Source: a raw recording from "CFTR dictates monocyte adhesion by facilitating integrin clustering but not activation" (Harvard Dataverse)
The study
The authors ask how CFTR, the channel mutated in cystic fibrosis, affects monocyte adhesion and the integrins involved. This collection holds flow-chamber recordings from three experiment days, with or without the chemokine CCL2 and with 0, 10 or 50 µM CFTR inhibitor, so that conditions can be compared.

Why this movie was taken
It is one of several fields with CCL2 and 50 µM CFTR inhibitor (compound and timing not recorded). Monocyte source is not recorded for this assay; other folders use human blood monocytes. The paper describes a chamber coated with P-selectin and ICAM-1. Single-panel greyscale transmitted light with DIC-like relief; no fluorescence, and integrins are not labelled. Dark bands at top or bottom appear to be channel walls. Flow runs right to left (inferred from motion); shear stress is unknown. 512 x 512 px, about 0.97 µm per pixel (inferred). All 30 raw frames, 0.1 s apart (rate inferred), 0 to 2.9 s; fixed contrast, no registration or shading correction. No addition during the movie is recorded; time since perfusion began is unknown. Cell density varies between fields. 'Adherence' names the assay, not each cell's behaviour. The field was not chosen for what it shows.

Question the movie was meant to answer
Under flow, with CCL2 and the inhibitor, which cells move, how fast, and which stay in place?

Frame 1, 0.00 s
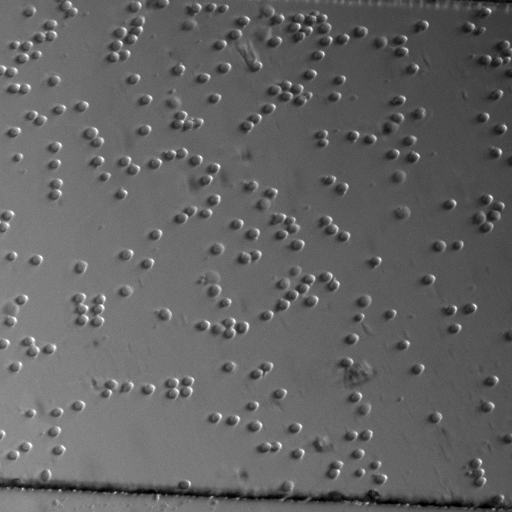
This flow chamber models the first steps by which monocytes leave blood. Coated P-selectin stands in for inflamed endothelium: in other work it binds PSGL-1 on monocyte microvilli through short-lived bonds, so cells tether and roll as bonds form ahead and break behind. CCL2 signals through CCR2, and β2 integrins such as LFA-1 then both activate, with help from talin, and gather into clusters that grip ICAM-1 and arrest the cell. Related work reports that monocytes lacking CFTR, an anion channel, fail at the clustering rather than the activation (PMC13685610). The inhibitor tests whether arrest needs CFTR; one field without its controls cannot settle it.

In this frame, some two hundred cells, roughly 11 µm across, lie at nearly the same focal level, consistent with cells settled on or near the coated floor. Most remain round, without obvious spreading or a leading edge, so they have probably not begun crawling. Many sit in pairs, strings and compact clusters, which could reflect capture by already bound neighbours, or simply settling and crowding. A few larger, paler, blurred bodies may be cells at another height or damaged cells. Roundness fits free, rolling or newly arrested cells alike, so only displacement over the next frames can separate them.

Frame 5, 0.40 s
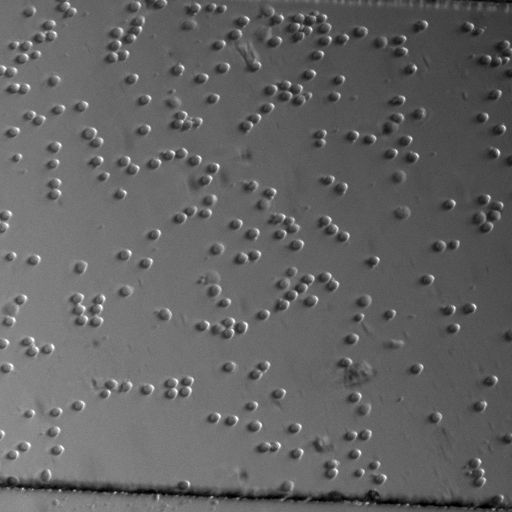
Most cells are creeping rather than standing firm, which fits P-selectin bonds forming and breaking under each cell. Over 0.4 s about two thirds advance less than 1 µm, a quarter go 1-2 µm (roughly 3-5 µm/s), a few go 3-5 µm, and the fastest covers about 7 µm (18 µm/s). Others hold still beside moving neighbours, so each cell's own bonds probably set its pace. Free cells near the wall would typically move much faster. Holding still this briefly cannot separate integrin arrest from a pause in rolling.

Two cells let go. One beside the upper channel wall fades with a faint downstream smear at 0.20 s and has left by 0.30 s, so its bonds failed and none caught it in its old place. The other, a slow roller, becomes a blurred downstream streak only at 0.40 s. It moved roughly its own diameter within the exposure, so its last bonds have probably failed too.

Most larger, paler bodies do not move, so they are probably attached, perhaps flattened or damaged, rather than drifting above the floor.

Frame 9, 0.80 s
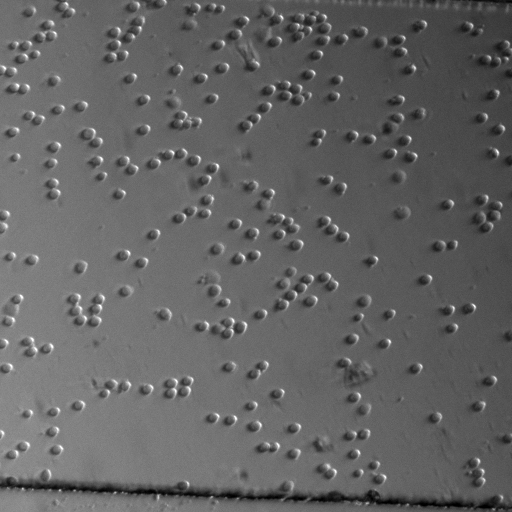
The monocytes keep rolling slowly, and the cell that streaked at 0.40 s has been caught again. By 0.50 s it is sharp and round, about 14 µm beyond its place at 0.30 s, then creeps only about 2 µm over the next 0.3 s. Its release was therefore a brief skip: probably most bonds broke at once and new P-selectin-PSGL-1 bonds formed almost immediately. Braking that fast does not require CCL2-driven integrin activation, and the continued creep argues against firm arrest.

Near the lower wall, one cell of a touching pair swings around its slower partner, moving about 8 µm in uneven steps, half of it in the last 0.1 s. Contact, or bonds between the cells, may be guiding it.

Elsewhere most cells again advance less than 1 µm, about a fifth go 1-2 µm and a few 3-5 µm, while roughly one in five stays in place through both intervals. These are better candidates for firm adhesion, though still not proof of it.

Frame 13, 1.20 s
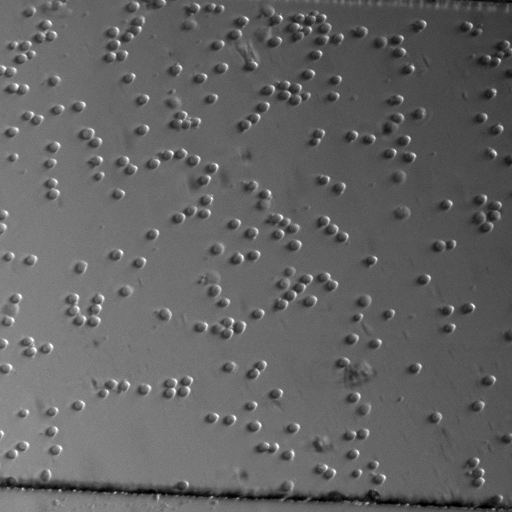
The rolling cells advance in stop-and-go steps that come at different moments. One near the lower wall slips about 3 µm by 0.90 s. The cell that skipped at 0.40 s lets go again and moves about 4 µm by 1.00 s. A third, well downstream, goes about 5 µm by 1.10 s after creeping only about 1 µm in 0.2 s. A flow pulse would push all three together, so staggered skips point to local failure of the few bonds holding each cell. In neutrophils rolling on P-selectin, the breaking of a single load-bearing membrane tether produces such a forward microjump (PMC4928115).

The twice-released cell then brakes gradually, by about 2.5 µm and then 1.5 µm in successive 0.1 s steps. New P-selectin bonds loading up, or stretched membrane tethers taking the strain, could do this; neither is visible. All three are held again and stay round, as in ordinary selectin rolling.

Several single cells hold position throughout, which strengthens the case for firm adhesion. A compact foursome nearly does, but its members have crept about 1-3 µm since 0.00 s, so it is rolling very slowly. Whether integrins hold the still cells, and whether CFTR inhibition alters how many stick, remains open.

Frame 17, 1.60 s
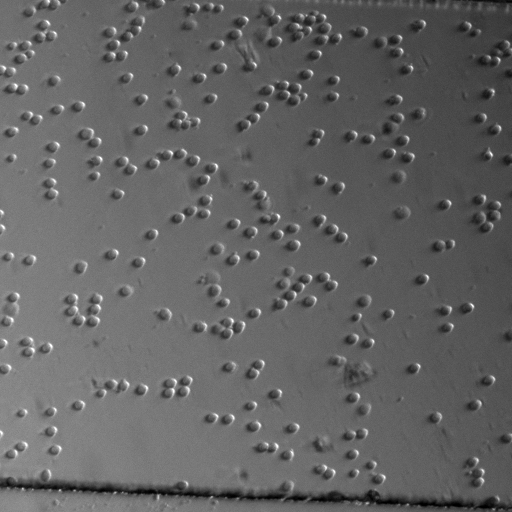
The bonds holding one slowly rolling cell give way abruptly. The cell beside the dark, irregular patch creeps until 1.50 s, then smears downstream at 1.60 s, much like the earlier skip at 0.40 s. Whether it is recaptured is not yet visible.

Near mid-channel, a small cell leaves its place in a short string by 1.30 s. A small body is then clear on the downstream side of its neighbour and stays there through 1.60 s. Probably the cell slipped over or around that neighbour, some 15-20 µm, and was caught again by the floor or by the cell itself, though their overlap leaves its identity uncertain.

Farther upstream, the cell that skipped at 0.40 and 1.00 s closes on a stationary neighbour, covering about 7 µm in shrinking steps, from roughly 2.5 to 1 µm per 0.1 s. It slows while still short of contact, so collision is not the brake; strengthening floor bonds or stretched tethers could be.

The compact foursome keeps creeping, by up to about 1 µm. Cells stay round, so arrest and spreading remain unproven.

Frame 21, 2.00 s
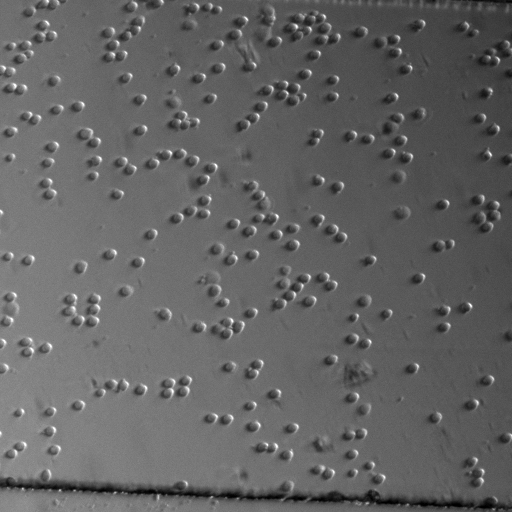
The monocyte beside the dark patch was recaptured after its bonds gave way. By 1.70 s it is sharp and round again, about 4 µm past the centre of its 1.60 s smear. It creeps about 1 µm more by 1.80 s, then barely moves. New P-selectin bonds could brake it this way. Integrins might add grip during the pause, but 0.2 s is too short to show that.

The small cell in mid-channel now peels away from its neighbour, speeding up from about 0.5 to 2.5 µm per 0.1 s, as if the links holding it there were failing one after another. Its separation as a distinct round body supports the idea that it passed the neighbour and was briefly held there. Near the upper wall, another cell slides about 5 µm along the side of a larger, pale body it was already next to, some 3 µm of it in one step by 1.90 s.

One smaller pale cell also creeps 3-4 µm while the pale cell touching it stays put, so paleness does not reliably mark immobility. In the compact foursome the downstream pair shifts another 1-1.5 µm, so its slow rolling continues.

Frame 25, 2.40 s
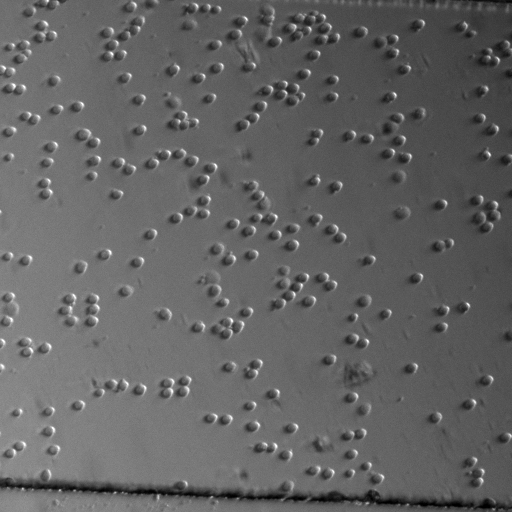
The monocytes keep rolling through separate bond failures, and here touching cells part company. In the U-shaped group downstream, the cell at the base creeps about 2 µm up to 2.30 s, then slips another 4 µm by 2.40 s, leaving an upstream neighbour that advanced only about 1 µm. Another member of the group moves about 3 µm while the cell beside it barely shifts. Contact with the upstream neighbour is evidently too weak to make them travel together. On its other side, though, a thin strand with a knob runs from the base cell toward the member ahead, and the slip brings these two closer. The strand may be a stretched membrane link that helped pull the cell forward, though failure of its floor bonds alone would look similar.

Just above this group, the cell that skipped at 1.10 s creeps only about 0.7 µm until 2.20 s, then advances about 2.5 µm and 2 µm in the next two 0.1 s steps, so a slow spell need not lead to arrest.

By contrast, an irregular cell between them and two larger cells slightly upstream stay put. Firmer, broader attachment could explain that, and integrins might contribute, but damage or a different cell type would also fit.

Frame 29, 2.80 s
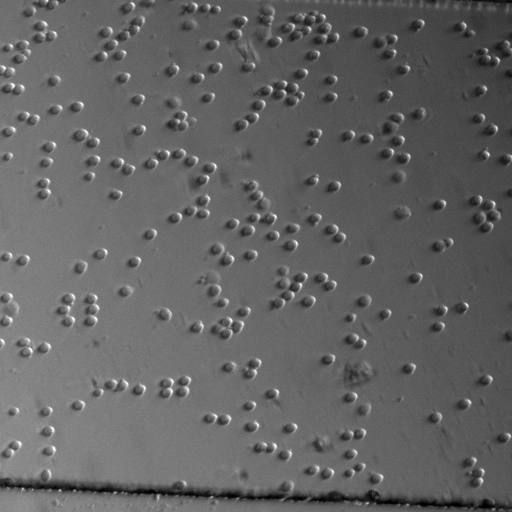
The monocytes keep rolling at separate paces, and the one that slipped at the base of the U-shaped group has been braked. It moves only about 3 µm in 0.4 s, in steps that shrink from about 1.5 to 0.3 µm, after covering about 4 µm in 0.1 s, so fresh P-selectin bonds have probably taken the load.

The single cell just above advances about 4 µm, less than 1 µm of it before 2.50 s, then up to 2 µm per 0.1 s before slowing. The next cell upstream moves about 3 µm more evenly, as expected if its bonds turn over more steadily. Near the lower wall, a cell advances about 6 µm onto a nearly stationary neighbour; whether contact holds it is not yet clear.

By contrast, the irregular cell and the two larger cells upstream remain fixed, while the compact foursome creeps on by up to about 1 µm. The fixed cells strengthen the case for firmer attachment, but they do not spread, and neither integrin engagement nor an inhibitor effect can be read from this field alone.

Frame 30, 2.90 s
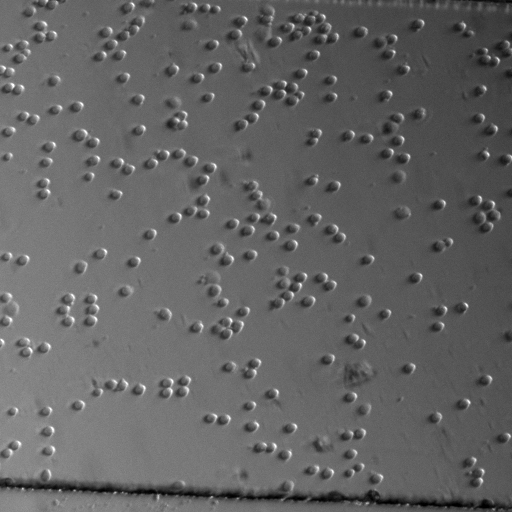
The monocytes keep their usual pace in this last 0.1 s, about 0.2 µm on average, while one that had been rolling within a cluster is released. In the upper downstream half, the upstream member of a cluster of four had crept about 6 µm by 2.70 s. At 2.80 s it keeps its outline but loses much of its contrast, as expected if it left partway through the exposure, and by 2.90 s its place is empty. The other three stay, and the shading of the most downstream one deepens from 2.80 s on, so the released cell has probably slipped over the cluster and overlaps it; being swept away unseen is the alternative. Either shows that belonging to a cluster does not hold a cell firmly.

A few small cells creep about 1-2 µm, while the irregular cell and its larger companions stay in place.

Some movers appear to roll in the literal sense: a mid-channel cell carries a surface knob that has passed from its downstream to its upstream side since 0.00 s, as the cell travelled 17 µm, about half its circumference. Over 2.9 s, slow stop-and-go rolling therefore coexists with persistent holding. That fits selectin bonds plus possible integrin arrest, but whether CCL2 or CFTR inhibition sets the balance needs the matched controls.

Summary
P-selectin normally holds monocytes through short-lived PSGL-1 bonds, while CCL2 can push β2 integrins to grip ICAM-1 and stop them. Most cells here behave as selectin bonding predicts: they creep downstream far slower than free cells near the wall probably would, with skips and braking. One cell streaks at 0.40 s, is held again by 0.50 s, lets go once more at 1.00 s and then slows; another smears beside the dark patch at 1.60 s and is recaptured by 1.70 s. Steps of different cells are uncorrelated, which points to separate bond failures rather than flow pulses. Touching cells also separate: the base cell of the U-shaped group slips from its upstream neighbour by 2.40 s. Two cells leave without clear recapture, one near the upper wall by 0.30 s and one from a cluster by 2.90 s. About one cell in five, many of them paler, holds throughout. The compact foursome creeps about 3-6 µm, so it rolls very slowly. No clear spreading appears. Most cells lack a mark that would show turning, but a knob on one crosses from its front to its rear over 17 µm of travel, as rolling predicts.

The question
Largely answered for this field. Between 0.00 and 2.90 s, about half of some 220 tracked cells move 5-13 µm (2-4 µm/s), a quarter 2-5 µm, and fewer than a tenth 13-25 µm. Two exceed this: the repeated skipper covers about 42 µm (15 µm/s), most of it by 1.60 s, and a small mid-channel cell probably about 35 µm. About 44 cells (20%) stay within 1 µm. Almost none fall between 1 and 2 µm, and no cell that held for the first 0.8 s later moved more than 1 µm, so the holders look like a separate group. That suggests firm adhesion but does not prove integrin arrest.

Other fields of that day, tracked alike, hint at a treatment effect. The share of holders is 5% and 19% in two fields without CCL2 or inhibitor, 1% with 10 µM inhibitor alone, 85% with CCL2 and 10 µM, and 20% in another CCL2 and 50 µM field. This field therefore rolls more like those without CCL2, as if 50 µM blocked CCL2-driven arrest. With one or two fields each, unknown shear and no CCL2 field without inhibitor compared, that is only a lead. Cells too fast to record may be missed.

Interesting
1. Paler cells are overrepresented among the holders: more than half of the palest quarter hold, against about 7% of the rest. They could be flattened, damaged or another cell type. I am fairly sure of the association, unsure of the cause. Viability dye, CD14 staining and contact-area imaging would separate these.

2. Some moving cells slow near stationary ones, as the 42 µm traveller does between 1.60 and 2.90 s. Neighbours might shelter cells from flow, or L-selectin and PSGL-1 might link them, as in neutrophils that tether to others rolling on P-selectin (PMC5437312). Slowing before contact is clear in one case; its cause is a guess. Compare braking near cells and on bare floor at different densities, with L-selectin blocked.

3. The foursome's creep shows that very slow rolling can pass for arrest by eye in short windows. I am confident of the displacement, but not of its mechanism; partly activated or poorly clustered integrins, or many selectin bonds, could produce it. Longer recordings with β2-integrin or P-selectin blockade, with and without inhibitor, would test this.

